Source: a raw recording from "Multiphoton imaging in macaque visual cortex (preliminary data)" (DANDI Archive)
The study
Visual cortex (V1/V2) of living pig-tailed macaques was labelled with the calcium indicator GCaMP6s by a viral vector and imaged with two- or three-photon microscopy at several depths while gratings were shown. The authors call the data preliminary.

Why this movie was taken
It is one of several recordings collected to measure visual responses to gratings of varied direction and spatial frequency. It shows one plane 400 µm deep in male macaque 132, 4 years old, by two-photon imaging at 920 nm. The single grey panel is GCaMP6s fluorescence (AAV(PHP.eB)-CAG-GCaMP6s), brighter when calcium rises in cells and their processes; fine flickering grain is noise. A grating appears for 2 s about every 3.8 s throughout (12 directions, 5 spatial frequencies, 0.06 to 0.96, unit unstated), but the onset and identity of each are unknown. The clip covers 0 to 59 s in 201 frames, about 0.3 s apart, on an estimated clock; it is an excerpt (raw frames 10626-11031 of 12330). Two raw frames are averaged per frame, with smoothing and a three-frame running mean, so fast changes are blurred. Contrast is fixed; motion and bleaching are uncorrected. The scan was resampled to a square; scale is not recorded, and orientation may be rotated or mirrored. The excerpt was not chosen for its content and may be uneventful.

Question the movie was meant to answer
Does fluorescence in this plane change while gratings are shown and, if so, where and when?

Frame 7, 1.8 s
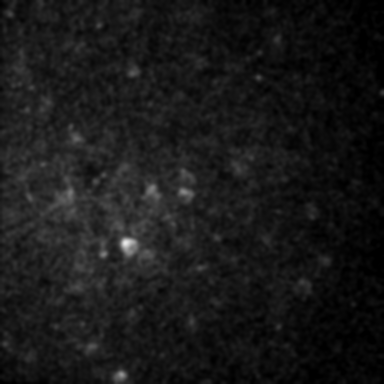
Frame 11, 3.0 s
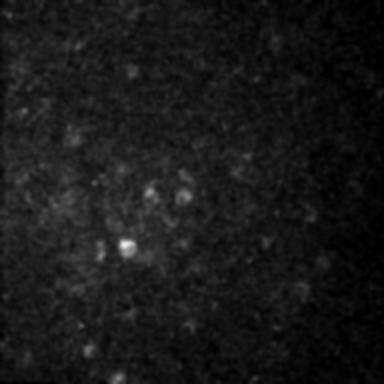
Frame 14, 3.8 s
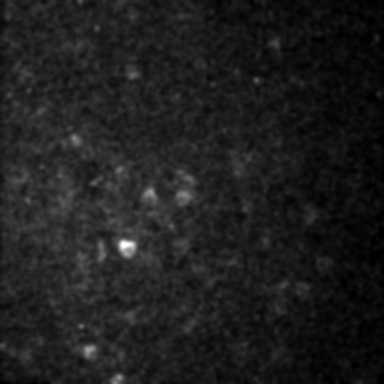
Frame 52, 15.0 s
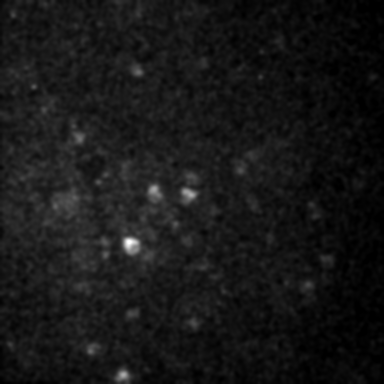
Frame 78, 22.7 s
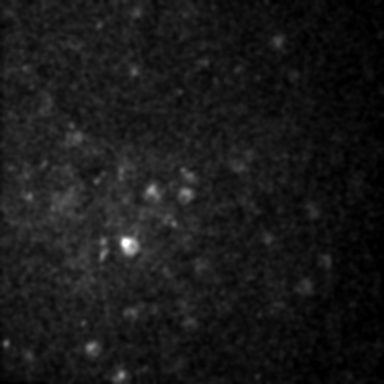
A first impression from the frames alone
Two successive activity states seem to recur in the same order five beats later. Seen: the rise near 5.3 s reaches the dim side and the far soma. The next, near 9.7 s, is centred on the bright side and drives the tapered soma's partner and edge somata. Five beats later the order repeats: 24.8 s recruits the dim side and the far soma again, then 28.3 s recruits the partner and edge somata with little dim-side response. Background: the set has five spatial frequencies, so a five-trial block is one possible cause. Inference: the stimulus order may be readable in the population state without a log. The match is imperfect, since the partner also joins at 24.8 s. The order does not clearly recur near 43.4 and 47.5 s, and the large rise at 58.7 s falls outside it, so chance is a serious alternative.

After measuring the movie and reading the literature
One matching pair of response maps, no rhythm
In one minute of monkey visual cortex, one pair of diffuse brightness maps returned in the same order about 19 seconds later, but only 33 of 60 cell-sized spots kept their preference, as chance predicts, and the pattern neither continued nor convincingly appeared in five other movies.

The decisive test, comparison with the stimulus log, cannot be run, so which grating caused which map is unknown.

The plane brightens at about the grating rhythm (fitted period 3.76 s). Four early rises stand out among 16 beats, at 5.3, 9.7, 24.8 and 28.3 s, with another at 58.7 s. In the diffuse signal the first reader is right. The rises at 5.3 and 24.8 s reach the dim side (ratio to bright side 0.56, 0.69), those at 9.7 and 28.3 s much less (0.28, 0.10). Relative-brightness maps match in the stated order (r=0.67, 0.78) and oppose when swapped (-0.72, -0.48).

The cells do not support two population states. Only 33 of 60 cell-sized regions keep their preference between the two members of each pair (p=0.52), no better than other couples of beat pairs (19th of 91); among those with large differences both times, 14 of 21 agree. The partner and bottom edge soma rise strongly at 24.8 s as well, a second edge soma rises at all four beats, and 58.7 s mixes both sets outside the series. After neuropil subtraction 24.8 s resembles 9.7 s (r=0.52) more than 5.3 s (0.29).

Nor is a five-beat rule shown. Grid lag 5 gives p=0.019, but 0.14 over eight lags, with a somewhat liberal test (12% false positives); somata give 0.088, and lag 9 is stronger than lag 5 in somata. The seven lag-5 pairs not touching the four beats show nothing (r=-0.05, p=0.36). None of five other movies convincingly repeats it, although the test catches an implanted block at half variance 60 of 60 times in each. A weak block could still hide: regressing out image shift strengthens grid lag 5 (corrected p=0.006-0.017 for dF/F), the main evidence against my reading.

Movement touches single cells. The far soma follows displacement even outside the large rises (r=0.36), and displacement had the same direction at 5.3 and 24.8 s, so its return may be partly a focus shift (inference; depth was not measured). Frame averaging cannot copy a map 19 s later; a short excerpt can catch a chance pair.

The likeliest account (inference) is ordinary: similar gratings produce similar broad maps, and one ordered pair fell five beats apart. Reliable grating-informative neuropil is published for mouse, and stimulus-dependent, clustered maps for macaque V1. The dataset record reports none of this.

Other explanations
1) Five-frequency trial blocks with partly repeated order: about 12%. For: grid lag 5 and its survival of shift regression. Against: strong fixed cycle would be detected (100% at half variance) and is absent from same-animal movies 351 and 353; 43.4 and 47.5 s do not continue it (mean-removed r=-0.05 and 0.07). A weak or shuffled-within-block order could be missed. Test needed: log.
2) Displacement or focus change as main cause: about 15%; contributor for some cells more likely. For: shift (dy,dx) -2.3,+3.0 at 5.3 s and -0.5,+1.0 at 24.8 s versus 0.2,0.0 and 0.6,-1.8 at 9.7 and 28.3 s; outside the big beats far soma follows the shift axis r=0.36 (slow, all frames, 0.87), bright soma 0.46, paired spots 0.59, edge soma -0.39. Circular-shift test: far and bright 0.0, paired spots 0.033, but edge soma 0.11 and partner 0.58 not significant. Against: regression on shift leaves the grid matches. Axial movement is unmeasured, and regression extrapolates from quiet frames.
3) Arousal or spontaneous states unrelated to gratings: about 5%. Peaks broadly keep beat time, but 34.5 and 38.1 s are irregular. No behavioural record to test it.
4) Processing. Averaging and the three-frame mean smear adjacent frames (under 1 s) and cannot copy a map 19 s later; no adjacent identical frames. Excerpting can: a 16-beat window may catch a chance pair. dF/F over a dim edge inflates right-side weight; left two thirds alone gives weaker matches, 0.31 and 0.40.

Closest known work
PMC5519560 (nearest; passages opened): mouse V1 neuropil responses to gratings are more reliable than neighbouring somata and discriminate direction about as well. Same: diffuse signal matches better than cells. Differs: mouse, known stimulus, many trials.
PMC4956408 (passages opened): widefield GCaMP in macaque V1 gives orientation maps correlated by stimulus similarity. Differs: coarse scale, averaged repeats, known order.
PMC7738493 (passages opened): two-photon macaque V1 tuning clusters at close distances. Differs: anaesthetised, GCaMP6f, rapid random gratings.
PMC4040453 (passages opened): single-trial direction decoding from mouse V1 populations. Differs: uses a log.
PMC8055908, PMC9848390: listed only, not opened. Left as new: only the claimed five-beat order, which is not established.

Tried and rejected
Z-scored ROI vectors at fixed-phase beats: 5.3-24.8 r=0.20, lag-5 p=0.22, but they equalise noisy regions. Neuropil-ring vectors there: lag-5 p=0.047, uncorrected. Raw grid maps: all lags 0.46-0.59, common brightening, lag-5 p=0.51. Sharpness as a focus proxy rejected because it tracks mean brightness (r=-0.92). Shift regression helps lag 5 but is post hoc. Beat times near 36-39 s are uncertain; alternative times changed little.

